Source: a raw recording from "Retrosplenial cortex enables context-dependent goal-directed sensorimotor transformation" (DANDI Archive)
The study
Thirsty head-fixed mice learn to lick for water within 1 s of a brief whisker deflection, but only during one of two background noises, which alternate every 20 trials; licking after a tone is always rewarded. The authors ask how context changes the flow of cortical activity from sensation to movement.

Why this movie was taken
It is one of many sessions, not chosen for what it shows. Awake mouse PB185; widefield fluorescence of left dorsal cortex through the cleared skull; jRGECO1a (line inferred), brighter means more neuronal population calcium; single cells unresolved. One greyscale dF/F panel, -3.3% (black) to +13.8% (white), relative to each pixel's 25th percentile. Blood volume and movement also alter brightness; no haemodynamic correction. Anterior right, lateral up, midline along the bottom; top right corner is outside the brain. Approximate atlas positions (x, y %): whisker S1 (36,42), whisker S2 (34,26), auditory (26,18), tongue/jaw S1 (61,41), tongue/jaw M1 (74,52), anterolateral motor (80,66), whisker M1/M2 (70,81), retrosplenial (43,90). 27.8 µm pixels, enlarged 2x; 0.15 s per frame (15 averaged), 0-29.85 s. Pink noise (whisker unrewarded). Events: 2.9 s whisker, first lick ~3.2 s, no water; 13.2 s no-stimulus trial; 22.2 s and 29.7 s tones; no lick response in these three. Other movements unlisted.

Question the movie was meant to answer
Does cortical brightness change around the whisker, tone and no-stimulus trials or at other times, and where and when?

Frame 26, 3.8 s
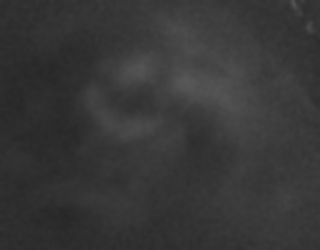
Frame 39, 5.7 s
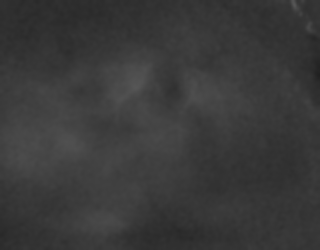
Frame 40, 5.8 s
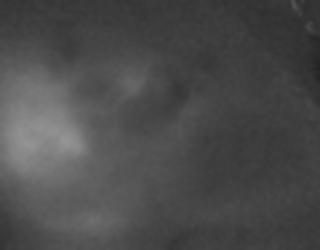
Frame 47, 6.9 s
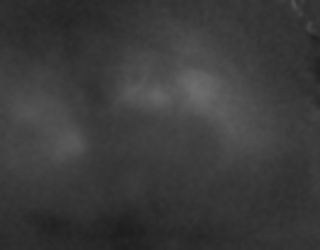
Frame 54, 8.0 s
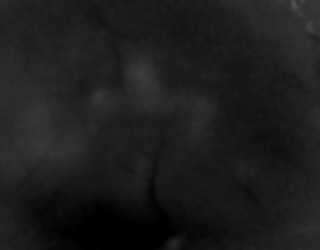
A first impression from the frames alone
Orofacial cortical state before each trial matches whether the mouse licks. Seen: tongue/jaw S1 climbs from 2.4 s and peaks just before the whisker deflection (2.9 s), the only trial with a lick. It is below the field mean before the no-stimulus trial (13.2 s). A dip spans the whisker S1 border to tongue/jaw M1 at 22.1 s, one frame before the first missed tone, and a broad sensorimotor quiet at 29.4 s precedes the second. Inference: the lick may depend more on whether the licking network is already up than on the stimulus. A tone arriving in a down state might then fail even though it always pays. Four trials cannot separate this from chance. Any trial-start rule that waits for quiet would also place dips before trials.

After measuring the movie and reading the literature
No clear sign that mouth cortex predicts licking
In one clip the mouse's tongue-and-jaw cortex was bright before the one trial with a lick and dimmer before two ignored tones, but it was brighter still before a no-stimulus trial without a lick, and across four recordings the lick trial was the brighter one in only 5 of 10 within-recording comparisons, too few to settle the question.

What came out against, or could not be tested, first. The claim needs many trials, jaw video and time since the last lick; none is available. With four movies my test finds a true 1 SD effect only about half the time, so the verdict is 'not supported', not 'disproved'. The alternative I find plausible for the missed tones, late-session disengagement, is equally untested.

The idea is that tongue and jaw cortex, if already active when a stimulus arrives, lets the mouse lick, and if quiet, makes even a rewarded tone fail.

Seen. Orofacial cortex brightens by about 4% in the half second or so before the whisker trial with the only recorded lick, without a global change, and a broad darkening comes just before the second missed tone. These values survive changes of ROI size and one-frame shifts. But the lick trial exceeds only 2 of 3 non-lick trials: the no-stimulus trial was brighter (3.40% vs 2.39%) without a lick. It is 'low' only relative to a whole-field, vessel-bearing brightening, probably movement and blood volume (inference). The orofacial dip before the first missed tone lasts one frame, and the frame beginning at the tone is already bright, whether evoked or spontaneous.

How unusual. The signal swings constantly; a quarter of windows are as low as before the first tone and 14% as high as before the lick. The raw contrast arises by chance in 20-23% of placements. After field subtraction it is rarer, p=0.03, which favours the reader but depends on the no-stimulus trial.

Other recordings. In four calcium movies (7 no-lick and 7 lick trials) the lick trial was brighter in 5 of 10 within-movie pairs; p=0.25 raw. The field-subtracted short window gave p=0.035, but 0.076 with exact two-frame windows and 0.31 without this clip.

Reading. Coincidental sampling of a fluctuating signal is most likely, about 60%. Disengagement could explain two successive misses: the clip is about 98% through its session and tone hits average 94%. Against it, fluctuation before the first missed tone was not larger than before the lick, nor did it separate outcomes. The lick trial also lacks the broad activation following 3 of 3 lick trials of this mouse in another session, so even the positive case is weak.

In print. Nearest is Mayrhofer 2019: pre-stimulus tongue-jaw motor cortex predicts lick direction and accompanies small jaw movements. Jacobs 2020 links global pre-stimulus fluctuation to misses, with slightly lower mean fluorescence before choices. The source reports jaws more open before licks and pre-stimulus correlations by correctness. The general idea is known; this clip adds no established part.

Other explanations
1. A small jaw movement below the lick sensor began before 2.9 s; rise and lick both belong to it. For: jaw more open before lick trials in the source paper; tjM1 activity accompanies small jaw movements. Against: no video here; similar rises occur with no listed event. About 35% for that single rise; not exclusive.
2. Orofacial level gates licking (the first reader). For: direction fits 2 of 3 comparisons in this clip; residual results above. Against: no-stimulus trial bright without a lick; 5 of 10 pairs; p=0.035 was one of 30 ROI-window combinations in a check, became p=0.076 with exactly two frames and p=0.31 without this clip; raw p=0.25. About 10%.
3. Blood volume or movement. Fits the 10-14 s brightening (vessels, whole-field, largest corner movement at 10.5 s), hence the no-stimulus level: about 80% for that component. Less likely for the sharp dips, about 10%: fast SD in tdTomato is 0.16-0.36 per 5 s vs 0.52-2.02 here, though that is another mouse. In that control raw level was higher before licks (2 of 2 above the one no-lick trial) while the residual went the other way.
4. Weak or spurious lick at 3.2 s. For: tj -0.53, field +0.25 afterwards, vs tj +2.25 to +3.14 and field +2.0 to +2.9 in 3 of 3 lick trials of the same mouse; no corner flicker. Against: one was rewarded, the pre-trial level was already high, and RSC (+0.95) and wM1 (+0.82) did rise. About 30%; untested without the lick trace.
5. Trial-start rule. It requires 2-5 s without licks, not cortical quiet; no consistent pre-trial dip is seen.

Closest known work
Nearest: PMC6859494 (Mayrhofer 2019; opened, passages). Pre-stimulus tjM1 activity, not wS1, predicted lick direction and accompanied, partly causing, small jaw movements after a 3 s no-lick period. Same: tongue/jaw cortex before a whisker stimulus tied to upcoming licking. Differs: two-photon neurons, direction rather than lick/no lick, blocked design. Left as new: only lick/no-lick prediction by mean level, which this clip does not establish.
PMC7758730 (Jacobs 2020; opened, passages): global pre-stimulus 3-6 Hz widefield power, strongest in somatomotor cortex, higher before misses in visual and auditory tasks; mean baseline fluorescence slightly LOWER before choices. Same: pre-trial state and responding. Differs: power not level, global not orofacial; 0.15 s frames cannot measure that band.
PMC8285666 (Esmaeili 2021; opened, passages): orofacial cortex suppressed after a whisker stimulus, withholding early licks. Same areas; post-stimulus.
PMC13738511 (2026 preprint; opened, abstract only): resting cortex-wide mode phase at cue predicts a lever pull. General idea same; not licking.
PMC13313688 (source; opened, passages): jaw posture by lick outcome, pre-stimulus correlations by correctness.

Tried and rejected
Repeated frames: none; black clipping small in the relevant frames. Could processing create it? Averaging 15 frames (0.15 s) blurs one-frame dips and mixes the instants around a stimulus; per-pixel 25th-percentile subtraction sets a constant offset, so it cannot make within-clip rises or dips; 8-bit scaling and 0.8 px smoothing are small against these changes; lack of haemodynamic correction could and probably did shape the no-stimulus level; excerpting one 30 s clip out of a session gives four trials only. Windows of 1-2 s: raw effect vanishes (stat -0.09, 0.00), though residual at 2 s gave p=0.069. tjS1 at 0.3 s gave p=0.062. Pooled residual percentile AUC 0.82, p=0.027; 0.71, p=0.23 without this clip. Global level: p 0.55-0.72. Fast SD as predictor: no. Sensitivity: lick-related activation is plain in the same mouse's other movie; injected effects found 49% at 1 SD, 84% at 1.5 SD.

